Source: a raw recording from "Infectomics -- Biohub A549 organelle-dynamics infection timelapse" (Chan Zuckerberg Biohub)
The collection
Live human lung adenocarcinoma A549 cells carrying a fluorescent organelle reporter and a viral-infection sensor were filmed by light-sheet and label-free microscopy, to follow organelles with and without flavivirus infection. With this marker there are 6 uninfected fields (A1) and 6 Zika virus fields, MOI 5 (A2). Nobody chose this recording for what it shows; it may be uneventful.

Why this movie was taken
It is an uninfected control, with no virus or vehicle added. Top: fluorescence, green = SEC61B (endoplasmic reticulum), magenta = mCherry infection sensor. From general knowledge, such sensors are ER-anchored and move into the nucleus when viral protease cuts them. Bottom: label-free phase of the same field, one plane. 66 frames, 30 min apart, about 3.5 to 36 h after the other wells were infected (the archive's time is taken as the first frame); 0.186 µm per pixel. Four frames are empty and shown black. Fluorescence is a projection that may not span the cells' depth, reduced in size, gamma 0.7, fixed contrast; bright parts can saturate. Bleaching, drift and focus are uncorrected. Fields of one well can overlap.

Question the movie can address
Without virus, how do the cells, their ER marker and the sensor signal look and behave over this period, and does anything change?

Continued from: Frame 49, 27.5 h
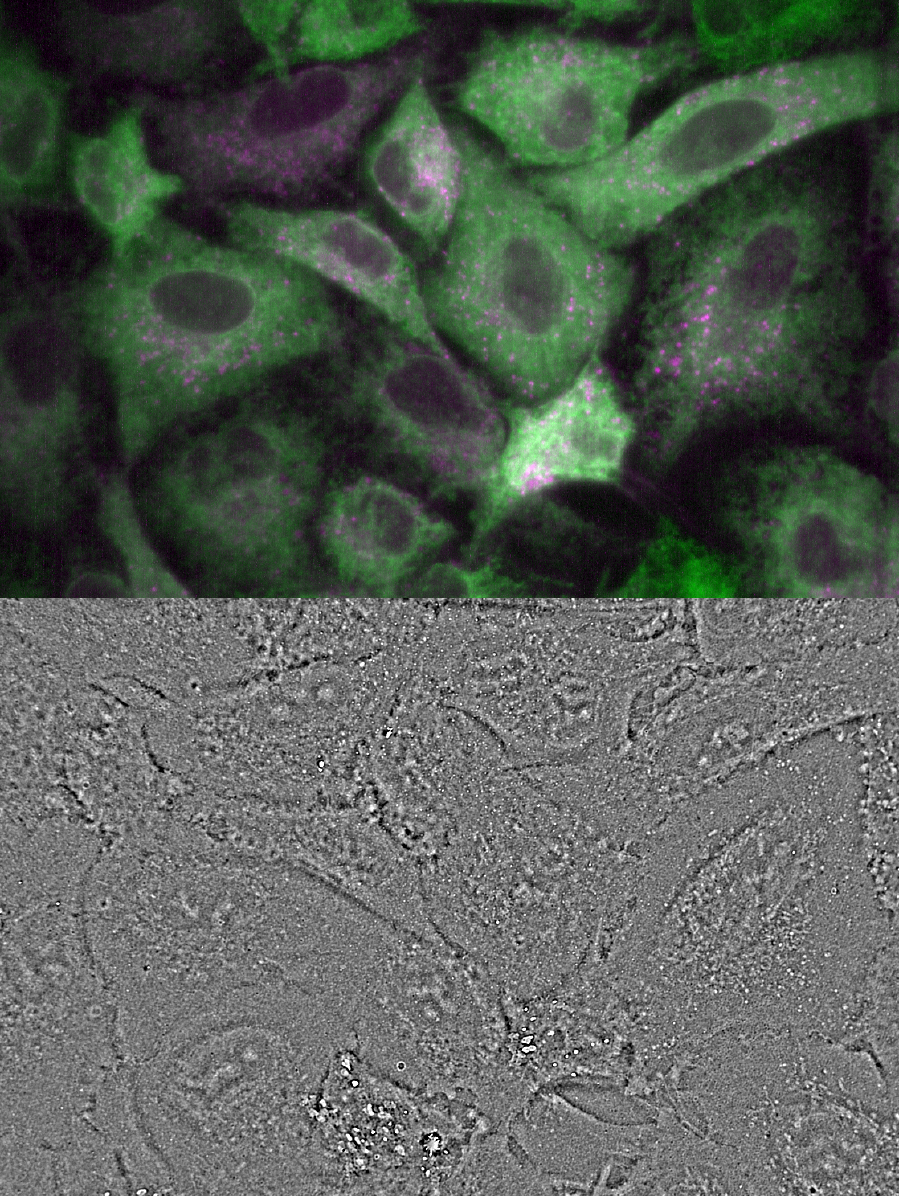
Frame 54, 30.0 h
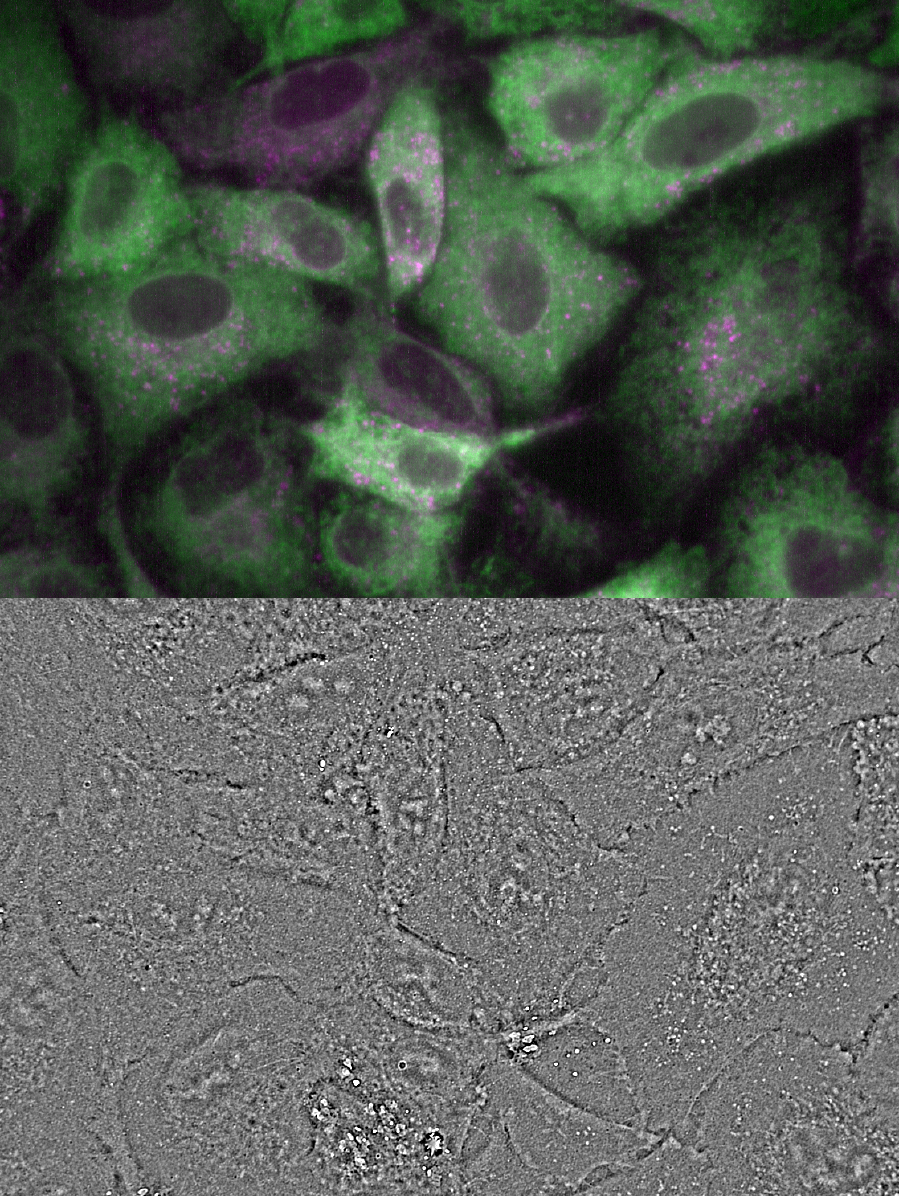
The bright triangular cell changes direction of migration by replacing its leading process. It stretches into a spindle by 28.0 h, then from 28.5 h pushes out a new process leftward beneath the dim central neighbour. The process broadens at 29.0 h and the SEC61B-rimmed nucleus follows. The lower process is absorbed, and by 30.0 h the former upper tip is a thin trailing strand. New protrusion followed by rear contraction probably drives the turn, with ER extending into each new front.

Recent daughters respread. The spiky upper-left cell becomes broad with a smooth oval nucleus, confirming division rather than death. The lower daughter of the upper-central pair withdraws its tail and widens, while its puncta-rich sibling elongates.

The lobed daughter nucleus at the lower left still shows two lobes, about 12 h after its first clear lobing, so this is a long-lasting shape rather than brief squeezing.

In the large right-hand cell puncta regroup while ER veils its nucleus. No nucleus fills with sensor.

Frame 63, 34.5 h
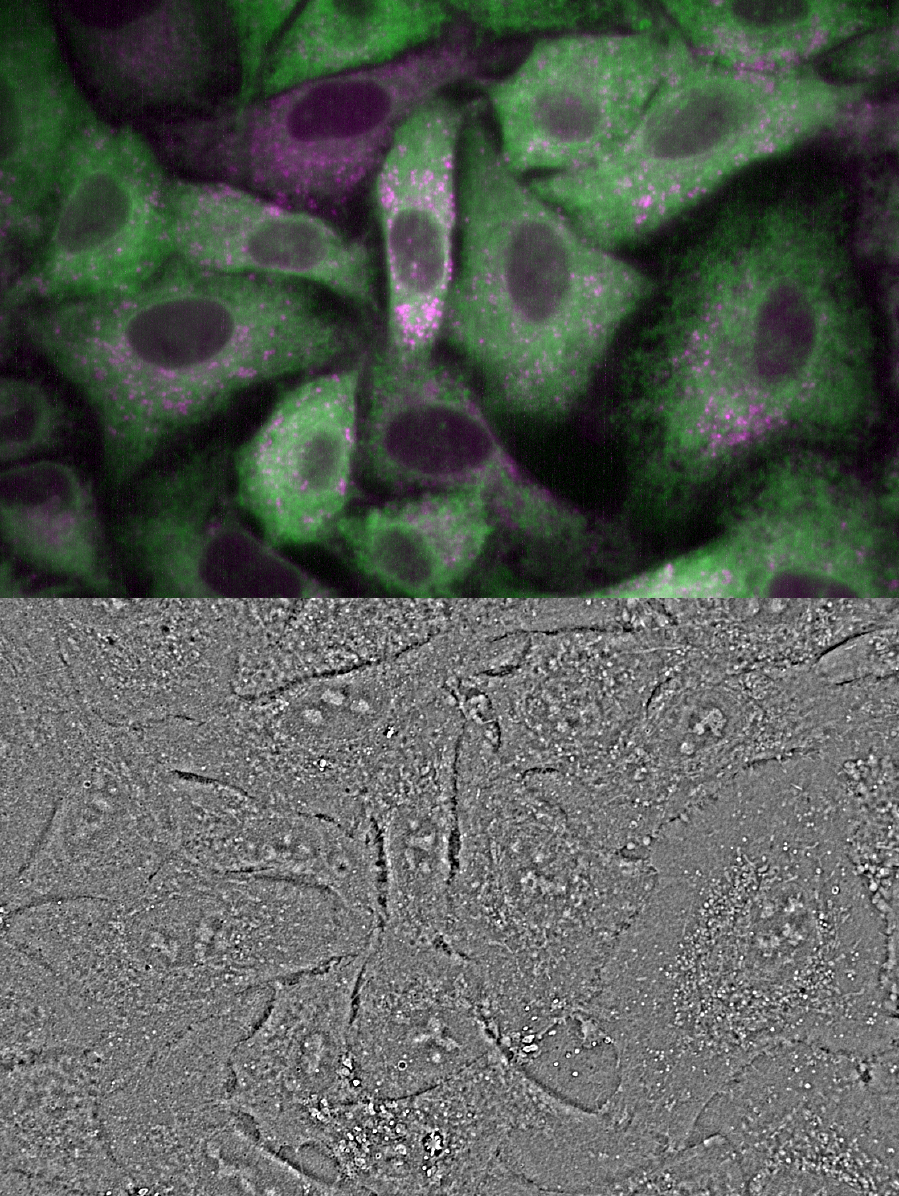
The bright migrating cell completes its turn by letting go behind. Its trailing strand is gone at 30.5 h and the body compacts with spiky margins by 31.5 h, as if the last rear adhesion released and tension recoiled. It then parts from the dim central cell, lengthens upright and smooths to an oval by 34.5 h. The dim cell's nucleus swings nearly horizontal meanwhile, with its SEC61B rim intact.

A dim cell at the left edge divides: it is a round body with a thick phase rim and an ER-poor centre at 33.5 h, two bodies at 34.0 h, and two cells with SEC61B-outlined nuclei by 34.5 h. The nearer daughter keeps its sensor on the side away from its sibling.

The lower-left nucleus is still creased into two lobes at 32.0 h and nearly a single oval by 33.0 h. Its lobing lasted about 14 h after division but was not permanent, which fits a slow, reversible deformation.

In the slender upper-central daughter, sensor puncta collect at the lower tip from 33.0 h, probably by vesicle transport; the right-hand cell's puncta also regroup beside its newly visible nucleus. No nucleus fills with sensor.

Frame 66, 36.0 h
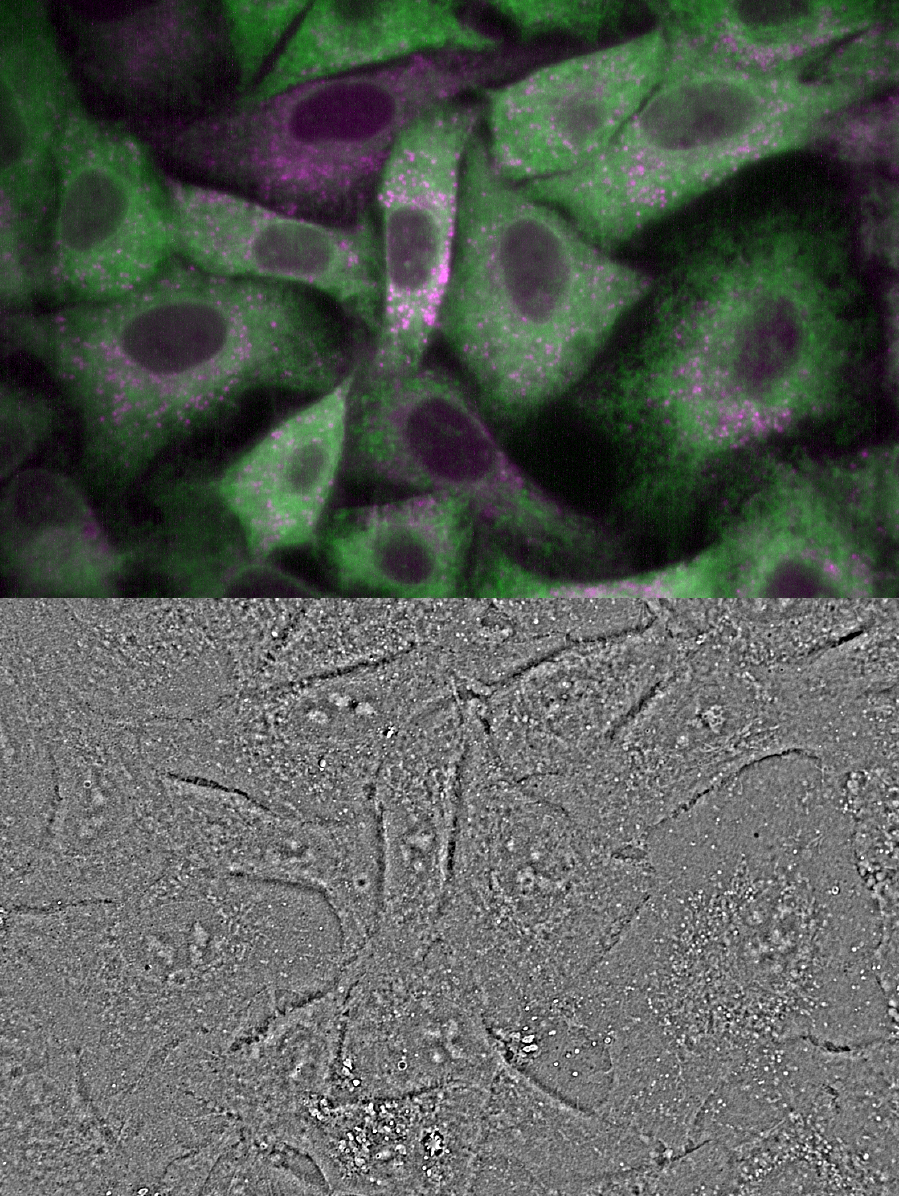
The bright migrating cell polarises again after its smooth oval phase. From 35.0 h it draws in its upper-left shoulder and edges down and left, while its upper corner stays near its neighbours and sharpens into a point by 36.0 h. A taut, straight phase border there fits contraction against a remaining adhesion. Beside it, the dim central cell's nucleus turns from horizontal to oblique, with its SEC61B rim intact.

The slender cell's cluster of sensor puncta loosens by 35.0 h and strings out along one side of the nucleus by 36.0 h, so the accumulation was transient, probably through vesicle transport. The newest daughters at the left edge flatten and dim, consistent with respreading, though softer focus may contribute.

One slow change does stand out. In the dim upper cell, a daughter of the first division, sensor signal in both cytoplasm and nucleus has roughly doubled since about 9 h, and it now outweighs its weak SEC61B. The nucleus stays dimmer than the cytoplasm, so this looks like gradual accumulation rather than release into the nucleus.

By 36.0 h the uninfected layer is still motile, with repeated divisions and reversible nuclear deformation. SEC61B keeps its perinuclear and lacy organisation, and no nucleus shows the strong filling expected of an activated sensor.

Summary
These A549 cells form a motile, dividing epithelial layer. Their ER, marked by SEC61B, is dense around the nucleus, continuous with the nuclear envelope and lacy at the periphery. Cells crawl, retract and respread throughout, and the ER follows them: the lacy-ER cell turned at 13.0–14.5 h and was still tethered to a neighbour at 16.0 h, while a bright cell wedged between neighbours (22.0–23.5 h), changed direction (28.0–30.0 h) and released its rear (30.5–31.5 h). The shared shift of the whole field at 4.0–4.5 h was stage drift.

About eight divisions occurred, around 7, 17, 19, 22.5–23 (two), 26–27 (two) and 34 h. The one at 19 h, at the right margin, and some others near edges are less certain. Cells rounded, their SEC61B rims disappeared where this could be seen, and daughters with new rims followed within about an hour. The first pair respread, ruling out death. I saw no clear death.

Several interphase nuclei became notched or lobed and then smoothed. Sensor puncta, probably lysosomal, repeatedly clustered and dispersed in the cytoplasm.

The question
The movie answers this partly. Cell behaviour is clear: without virus, the layer stays motile and proliferative. SEC61B keeps its perinuclear and lacy organisation (8.5, 16.0, 23.5 and 36.0 h). SEC61B signal in the central cell falls by about half over the movie while its sensor signal does not fall. Another field of the well also loses SEC61B signal, so bleaching is likely, though focus and expression cannot be separated from it.

The sensor's strongest signal remains in cytoplasmic puncta, with no sudden nuclear filling and no lasting jump after mitosis. In an infected field of this experiment, by contrast, many nuclei outshine their cytoplasm by about 21 h. The obvious nuclear tint at 23.5 h mostly reflects less SEC61B over the nuclei, since in the large right-hand cell the nuclear sensor signal stayed roughly level. The dim upper cell is different: its sensor signal roughly doubled in cytoplasm and nucleus between about 9 and 36 h, with the nucleus always dimmer. That does not look like activation, but low-level leakage of free mCherry cannot be excluded, and one field cannot set a false-positive rate.

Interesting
1. Nuclei deform reversibly, over very different times. The central nucleus gained a waist from 9.0 h and was oval by 12.5 h. A daughter nucleus stayed lobed from about 18 to 32 h before becoming nearly oval. Cytoskeletal squeezing is plausible for the first, uneven envelope reassembly for the second. I am fairly sure of the shape changes, less of the causes, because ER can veil a lobe. Three-dimensional imaging with lamin and DNA labels, with myosin inhibition, would test them.

2. Sensor puncta are inherited and placed away from the sibling after division (17.5, 23.5, 27.5 and 34.5 h). This could reflect lysosomes gathering at poleward centrosomes. Confidence is fairly good for the pattern, seen in at least one daughter of four divisions, and low for the mechanism. LysoTracker or LAMP1 plus a centrosome marker, and brief microtubule disruption, would test it.

3. One uninfected cell slowly gains diffuse sensor while its SEC61B stays weak. It may express more sensor, lose less of it, or release some soluble mCherry; confidence in the rise is moderate, in its cause low. Quantifying nuclear-to-cytoplasmic sensor in confocal stacks, with a non-cleavable sensor and a blot for free mCherry, would distinguish these.

